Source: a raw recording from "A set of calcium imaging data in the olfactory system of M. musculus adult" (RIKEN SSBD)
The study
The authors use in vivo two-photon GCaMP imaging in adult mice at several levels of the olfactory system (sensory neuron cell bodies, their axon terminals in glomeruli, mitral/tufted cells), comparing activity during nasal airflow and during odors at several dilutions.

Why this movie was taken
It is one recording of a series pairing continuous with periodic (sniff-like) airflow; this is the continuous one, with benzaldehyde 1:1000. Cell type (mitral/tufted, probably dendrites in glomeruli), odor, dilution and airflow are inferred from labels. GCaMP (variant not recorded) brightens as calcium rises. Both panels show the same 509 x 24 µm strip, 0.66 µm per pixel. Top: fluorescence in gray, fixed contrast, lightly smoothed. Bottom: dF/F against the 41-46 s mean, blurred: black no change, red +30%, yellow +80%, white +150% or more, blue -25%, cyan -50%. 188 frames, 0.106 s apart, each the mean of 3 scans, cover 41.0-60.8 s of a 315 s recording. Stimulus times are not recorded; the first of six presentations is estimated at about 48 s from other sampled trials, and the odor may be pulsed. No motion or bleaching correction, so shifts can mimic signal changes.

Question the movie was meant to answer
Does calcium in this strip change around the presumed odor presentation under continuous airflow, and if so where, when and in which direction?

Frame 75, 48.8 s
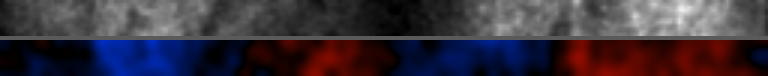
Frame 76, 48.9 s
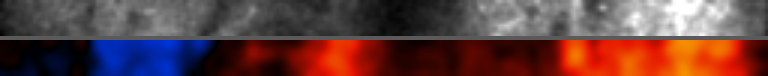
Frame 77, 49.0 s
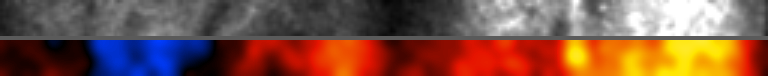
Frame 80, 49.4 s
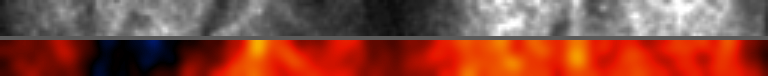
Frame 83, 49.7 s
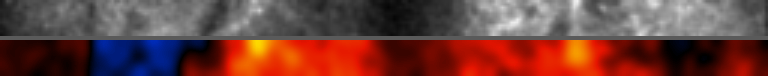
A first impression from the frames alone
Suppression starts before any visible excitation, recurs, then turns into excitation in the same glomerulus. Seen: these tufts are about 10% low at 48.7 s, before any tuft is clearly excited. They reach about 18% low at 49.0 s, recover near 49.4 s, fall again near 49.7 s, rise in one step at 50.1 s and are 28-32% high at 50.7 s. Established: mitral/tufted calcium can fall only if there is ongoing activity, and sensory axons can be driven by airflow. Inference: a single response that goes down, up, down and then up fits odor-evoked loss of this glomerulus's own sensory input (for example odor antagonism of its receptor), followed by late drive or rebound. Inhibition from the excited tufts visible here would have to act before they are seen to fire. A source outside the strip remains possible.

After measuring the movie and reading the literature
Odor dims one glomerulus, then brightens it
In 2 of 2 recordings of one strip of mouse olfactory bulb, a single resting-active glomerulus dimmed for about a second around the presumed odor arrival while neighbors lit up, then brightened itself; the recordings do not show that the dimming came first.

Mitral and tufted cells carry the output of each glomerulus, and their dendrites can dim only if they were already active. The first reader proposed that one bright glomerulus is silenced before its neighbors fire, so that inhibition from them cannot be the cause.

First, what could not be tested: no clean-air control, no valve times, one of six presentations per movie, no z-motion measure, and no signal from sensory axons, glutamate or interneurons. Link to odor is by timing only, and mechanism is open.

The down-up-down-up sequence is present in 2 of 2 recordings of this one glomerulus. Under continuous airflow it reaches -26%, nearly recovers, falls to -15% and then averages +31%; under periodic airflow, -28%, -6%, -23% and +31%. Sustained lows and highs exceed every reference window in both movies. The second low in the main movie is only slightly beyond reference. In the periodic movie the two expected sniff peaks at frames 77 and 83 are absent, although weaker peaks, down to about zero, also occur without odor.

That suppression starts first is not established in either movie. With the full region, dimming leaves its pre-odor range in the same frame in which others pass 3 SD: 75 in main and 76 in periodic. The tests are not unanimous. Three of eight sub-regions in main dim one frame earlier, by a small margin; none does in periodic, where four dim a frame later. A stricter 3 SD rule puts dimming later still. Each frame averages three scans, and calcium signals lag spikes by about a frame (PMC7378796), so the true order is unresolved.

Artefact is unlikely but not wholly excluded. Lateral movement is below 0.3 um and the dimming stops at the glomerulus's borders. Image contrast within it drops during the low and rises with brightness later. Fading activity explains both; defocus would need to repeat and reverse.

I rate bulb inhibition and lost sensory input as nearly equal (45% and 40%, judgment). PMC8059884, the nearest paper opened, reports suppressive and biphasic glomerular signals and favors input dynamics while leaving inhibition open. PMC8578712 shows MT suppression surviving GABA-B block but not APV+NBQX. PMC5890244 models lateral inhibition acting on late-activated glomeruli. What remains new is one example. The probable source, Iwata et al. 2017, was not accessible and may already plot it.

Seen: the sequence in one glomerulus, 2 of 2 movies. Inferred: its neural origin and the two-cycle account. Untested: cause, mechanism, other presentations, other animals.

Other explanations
1. Loss of the glomerulus's own sensory input, 40%. For: resting activity is sniff-linked in the periodic movie and its peaks vanish about when others light up; PMC8059884 found suppressive tuft calcium very rarely paired with excitatory glutamate; one-frame lead in 3 of 8 main sub-regions. Against: no lead in periodic; no axon or glutamate signal.
2. Interglomerular or local inhibition, 45%. For: other regions strongly active at the same time; in PMC8578712 MT suppression survived GABA-B block and was lost after APV+NBQX; in PMC8059884 suppression in anesthetized mice was more frequent in calcium than in glutamate. Against: no inhibitory signal seen; APV+NBQX may also remove the baseline; similar prevalence of both signals in awake mice in PMC8059884.
3. Ordinary sniff trough. Explains the f74 low in 2 of 2 movies, not the sustained low.
4. Motion or focus: about 8%. Lateral shift under 0.3 um. In-region contrast and correlation fall, as expected from either fading activity or defocus; a focus change would have to repeat in both movies, stop at this glomerulus's borders and then reverse.
5. Scattered light from the bright neighbor for the rise: unlikely in 65-118 um (full size at the far border, outlasts the neighbor); possible in 122-138 um.
6. Rebound versus slow direct drive for the late rise: undecided. In periodic it stays sniff-modulated near the resting phase (-177 versus -150 degrees).
7. Spontaneous change unrelated to odor: unlikely given two movies and timing, but no odor-free control.

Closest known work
NEAREST: PMC8059884 (opened): glutamate and tuft calcium in the same glomeruli. Biphasic glutamate responses in 3.5% and pure suppression in 7.2% of glomerulus-odor pairs; suppressive calcium coincided with excitatory glutamate in only 2 of 72 (anesthetized) and 5 of 92 (awake). Same: suppressive and biphasic glomerular responses, and the idea that reduced input explains them. Differs: no benzaldehyde continuous/periodic pair in passages read; interglomerular inhibition is kept open. Left as new: this one glomerulus's down-up-down-up course under both airflows, an example rather than a principle.
PMC8578712 (opened in passages): MT suppression persists under GABA-B block, eliminated by APV+NBQX and replaced by a slow tonic increase.
PMC11908152 (opened in passages): suppressed and excited MT glomeruli in one field across concentrations.
PMC6597857 (opened in passages): inhalation-linked suppression in 8 of 93 mitral and 5 of 240 superficial tufted cell-odor responses.
PMC5890244 (opened in passages): model in which late-activated glomeruli receive lateral inhibition plus feedforward excitation; the authors did not test it.
PMC7335155 (opened in passages): antagonism in odor mixtures, not loss of resting activity to one odor.
PMC13116878 (opened in passages): glomerulus-specific resting activity, partly airflow-driven.
PMC7378796 (opened in passages): sniff-locked activity; GCaMP6f delay of 75-100 ms relative to spikes, about one frame here.

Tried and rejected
'Suppression first' was dropped after onset by 3 SD, pre-odor range, interpolated 10% rise of excitation, and 8 sub-regions; the criteria do not agree exactly and all are reported. Single-frame and 3-frame falls do not discriminate; sustained windows do. The first registration script failed and was rerun. Window tests for the periodic movie, missing from the first version of this report, were run in a check, as were in-region contrast and predicted-peak residuals.

Processing: three-scan averaging (0.106 s) cannot create a half-second low or a rise of over 1.5 s, but can hide or blur an order of events under 0.1 s. Smoothing mixes light across borders by a few um and may affect 122-138 um. Contrast clipping affects bright regions at their peaks (23% of far-region pixels at f77 in main), not this region (about 0.008% of baseline pixels), and makes excitation amplitudes lower limits. The excerpt holds one of six presentations, so reproducibility across trials is unknown. Detector offset was not subtracted, so true percentages may be larger. Deconvolution was not attempted.

